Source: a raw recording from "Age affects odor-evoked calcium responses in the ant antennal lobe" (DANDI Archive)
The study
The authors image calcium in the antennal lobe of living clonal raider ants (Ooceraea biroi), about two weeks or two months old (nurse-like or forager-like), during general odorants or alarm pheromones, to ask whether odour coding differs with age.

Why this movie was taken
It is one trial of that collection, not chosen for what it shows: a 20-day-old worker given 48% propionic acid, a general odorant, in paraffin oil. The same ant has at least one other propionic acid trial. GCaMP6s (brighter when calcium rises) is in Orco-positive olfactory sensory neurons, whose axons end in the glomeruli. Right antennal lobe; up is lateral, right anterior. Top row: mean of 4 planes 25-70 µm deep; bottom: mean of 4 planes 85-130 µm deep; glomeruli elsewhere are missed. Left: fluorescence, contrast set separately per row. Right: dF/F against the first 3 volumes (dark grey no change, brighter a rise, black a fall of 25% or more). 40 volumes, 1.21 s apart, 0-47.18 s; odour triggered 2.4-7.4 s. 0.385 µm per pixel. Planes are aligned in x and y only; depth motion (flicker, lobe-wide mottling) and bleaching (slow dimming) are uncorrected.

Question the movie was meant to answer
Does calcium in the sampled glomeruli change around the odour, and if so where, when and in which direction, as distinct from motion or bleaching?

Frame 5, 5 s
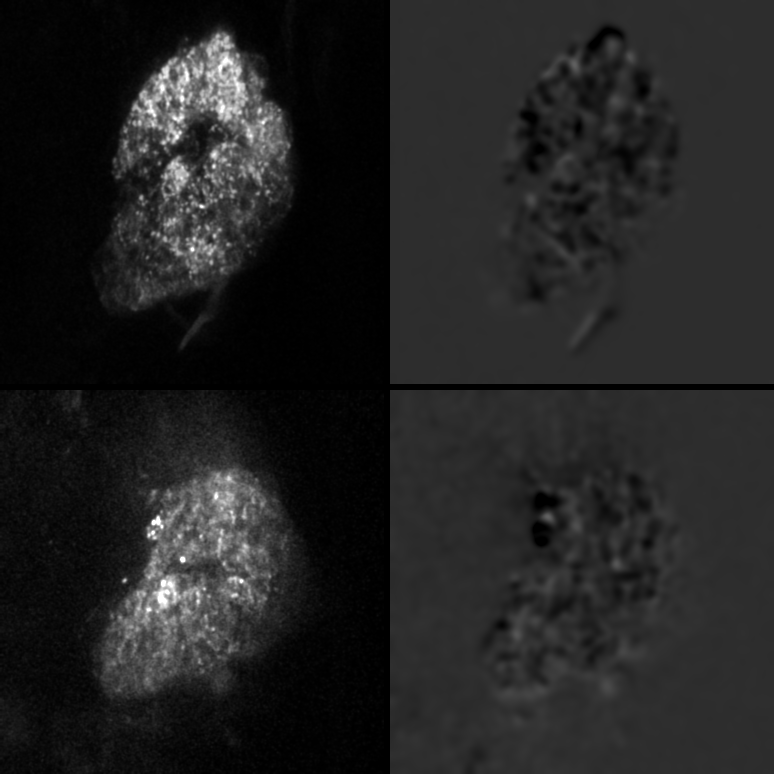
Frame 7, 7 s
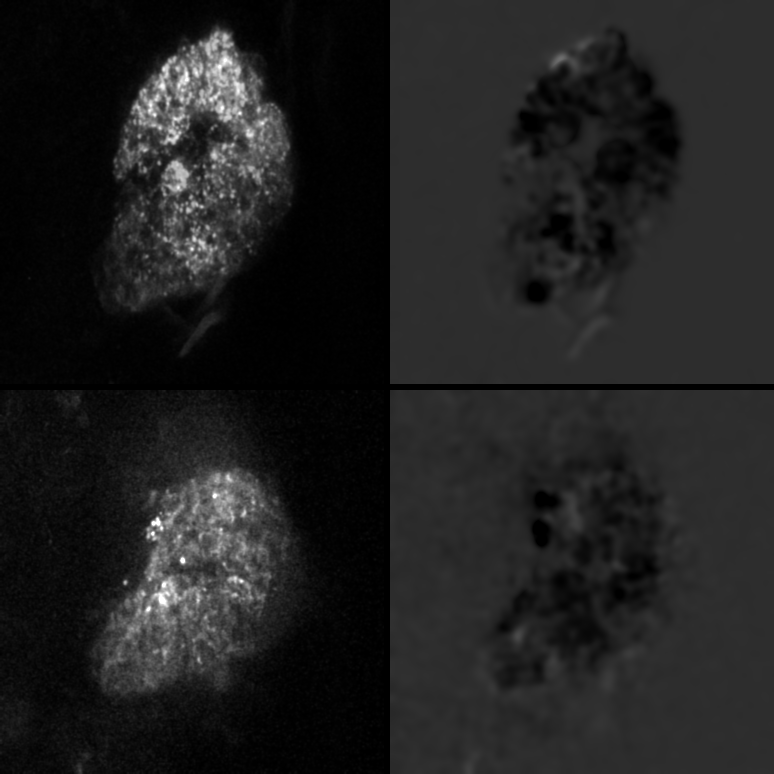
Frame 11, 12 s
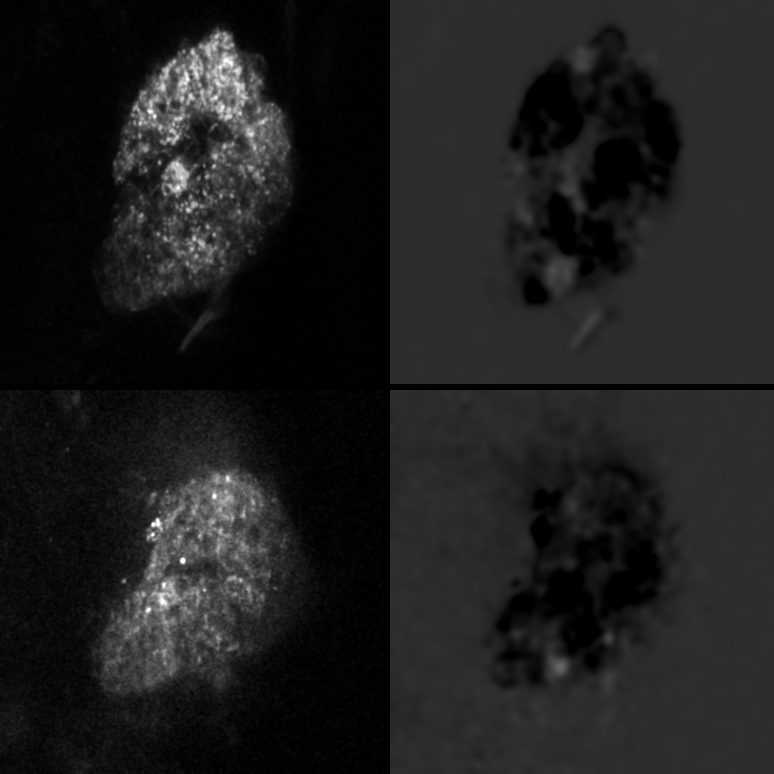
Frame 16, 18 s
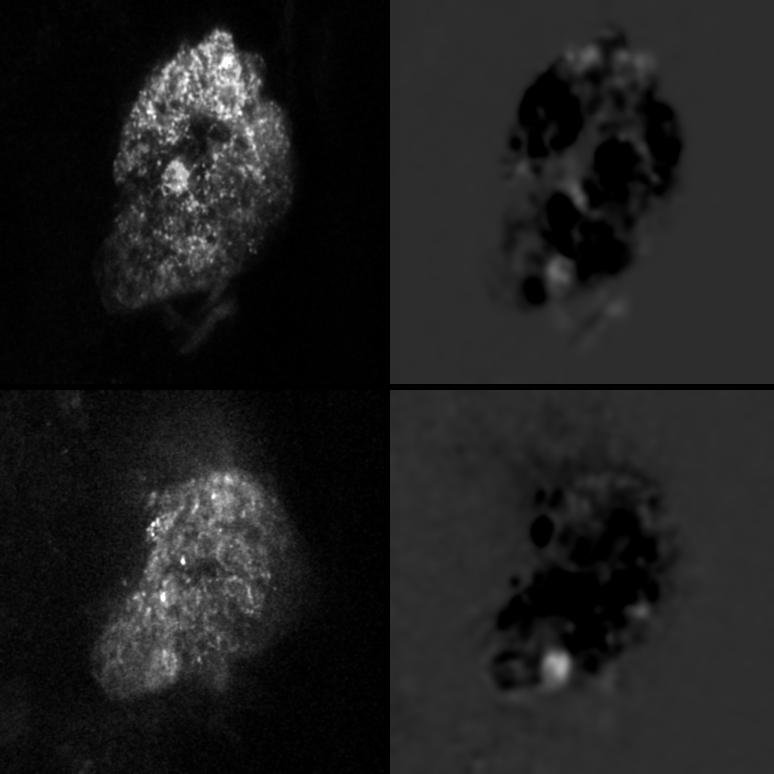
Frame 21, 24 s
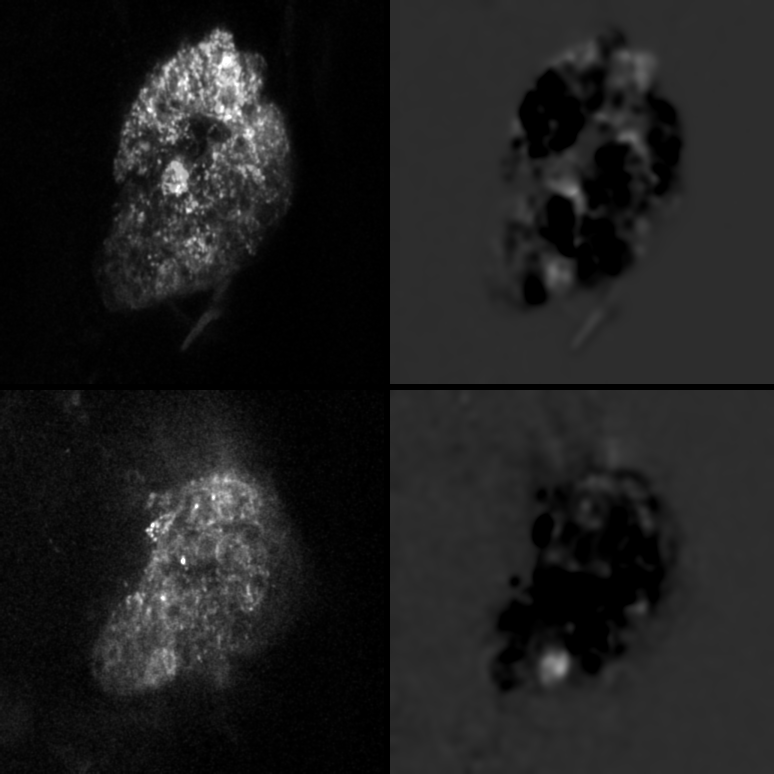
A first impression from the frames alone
Orco-positive sensory terminals dim in fixed, glomerulus-sized patches during and long after propionic acid. Seen: falls start as fine mottling at 4-5 s, become rounded patches by 7-8 s, deepen past odour end to at least 12 s, and keep their sites to 47 s. The notes record preserved axon grain inside them at 12 s, repetition in this ant's second acid trial, and no match in its ethanol trial. A general odorant is expected to brighten some glomeruli, yet here widespread dimming dominates. Inference: lower tonic receptor firing, GABAergic presynaptic inhibition, or acid quenching of GCaMP. The dF/F display clips at a 25% fall, so the true depth is hidden. A repeatable depth shift with each acid trial is not excluded.

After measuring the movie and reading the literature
Acid vapour dims many ant smell-nerve endings
When this ant was given strong propionic acid, large patches of its scent-nerve endings lost about a third of their calcium-sensor glow for at least ten seconds, in the same places on both acid trials but not on its ethanol trial; whether this is less nerve activity or acid acting on the sensor is untested.

The cause of this dimming is untested: no pH control, solvent trial, drug or 3D registration was available, and the deep planes partly failed the motion test.

What is seen is a loss of signal in shallow sensory axon terminals during strong propionic acid. By 14.5 s about half of the shallow lobe area is more than 25% below baseline. To avoid circular selection, I took the darkest and lightest quarters of the ant's other acid trial and read them in this movie: -35% against -7% at 14.5 s. In its ethanol trial the same two sets do not differ. Across movies, the shallow area below -25% is 0.47-0.59 in three of four acid trials, 0.16 in the fourth (three ants), and 0.02-0.04 in two of two non-acid trials.

Motion would replace the fine grain of axons. In the dark quarter the grain keeps a correlation of 0.86 at gain 0.59; in the light quarter it keeps gain 0.97, and no grain from the 39 s jerk is mixed in. At the jerk itself the correlation falls to about -0.1, so the test works. Bleaching is slower, and shallow medians partly recover in three of four acid trials.

Several measurements limit the claim. In deep planes the jerk maps explain 46% of the map's variance and lighter areas also lose gain; they did not recover. From about 24 s shallow grain degrades too, so persistence to 47 s is not secure. Ant C's grain was disturbed at its peak. Sites match between the two trials of one ant, not clearly between ants. Gain loss also accompanies late fading in ethanol, so it shows dimming, not its cause. Each panel averages four planes, so patches cannot be counted as single glomeruli.

Lower resting calcium is my leading reading. Fly receptor neurons lose constitutive activity to some odours, seen as falls of GCaMP in glomeruli; GABA acts on fly sensory terminals; ant projection neurons show decreases in 12% of responses. Acid quenching of the sensor remains a serious rival, weakened by buffered perfusion and odour aimed at the antennae.

The nearest report is the source paper itself: a very small negative deflection to propionic acid in two glomeruli of young ants. Its maximum projections and +0.2 threshold would miss broad falls. What is left as new is the extent and size of the fall in shallow planes. I judge it a new case of a known kind.

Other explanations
1. Depth shift. Shallow, before 18 s: about 0.08. Against: jerk-image grain coefficient about 0 (-0.02 to +0.04), map unlike the jerk (r=0.07-0.17), light quarter keeps gain 0.89-0.97. For: a shift or tilt in a direction unlike the jerk is not tested; jerks occur in both acid trials of this ant (frames 33-35) and in ant B (29-31). Deep or late: a substantial contributor. Deep light quarters also lose gain (0.64-0.69), so the grain test does not separate dim from undimmed there.
2. Bleaching alone (<0.03). All movies fade and ethanol reaches about -20% late. Local dF and grain gain also correlate in the non-acid movies (0.52 and 0.62) and late ethanol dimming has gain 0.66, so gain loss marks true dimming, not its cause. Against: speed, patchiness, odour specificity; shallow medians partly recover in 3 of 4 acid trials (-0.25 to -0.18, -0.29 to -0.22, -0.23 to -0.09), whereas non-acid ones only fade. Counter-evidence: main deep did not recover (-0.20 to -0.22) and ant B worsened (-0.14 to -0.30, with a jerk in that window).
3. Acid quenching of GCaMP (0.2-0.25). GFP sensors dim at low pH (established knowledge); every dimming trial used a weak acid and the fall is slow. Against: buffered perfusion at pH 7.0 and odour aimed at the antennae; some neuropil holds and a small deep spot rises, though in a noisy trace from the less secure planes.
4. Solvent or carry-over: not testable. Methods say each ant was first checked for constant baseline to paraffin oil.
5. Selection or regression to the mean: excluded for shallow planes by the cross-trial test.

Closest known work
Nearest: PMC11265976 (opened). Same dataset and odour; very small negative deflection in 2 focal glomeruli of young ants. New here: falls of about -35% over a large share of shallow neuropil, repeating at the same sites within one ant.

PMC5676773 (opened in passages): Drosophila OSNs inhibited by some odours through reduced constitutive OR/Orco activity, confirmed with GCaMP6m in glomeruli. Same kind of event; the passages read name acetophenone and linalool, not an acid, and one OSN type at a time.

PMC2841603 (opened in passages): Camponotus antennal lobe, 12% of responses were calcium decreases, slower than excitation. Differs: projection neurons; aldehydes, ketones and alcohols.

PMC4994068 (opened in passages): GABA receptors on fly OSN terminals, with post-pulse hyperpolarisation. Supports a circuit route only.

The authors' earlier ant imaging paper was not found or readable.

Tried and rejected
- Same recording twice: rejected. Background noise correlation between the two acid movies 0.09 and 0.05, lobes offset by 12-16 px.
- Display clipping or saturation: rejected by re-measuring from fluorescence.
- Circular patch choice: replaced by cross-trial quarters.
- Depth shift: rejected for shallow planes before about 18 s; not rejected for deep planes or late times.
- Projection: each panel averages 4 of 33 planes 15 um apart. Averaging cannot create an odour-specific fall from steady planes, but it blends glomeruli at different depths, hides axial shifts, and makes patch outlines and counts unreliable. The three-frame baseline includes the early fade (about 4% in the shallow main movie), which adds only a few percent.
- Common pattern across ants: not established with outline-only alignment.
- Ant C (rec_16036243): at frame 13 grain was disturbed even outside dim areas (0.71 outside, 0.67 inside), so motion contributes to its strong dimming.
- No published acid-evoked dimming of ant OSN terminals was found; the search covered titles and abstracts only.

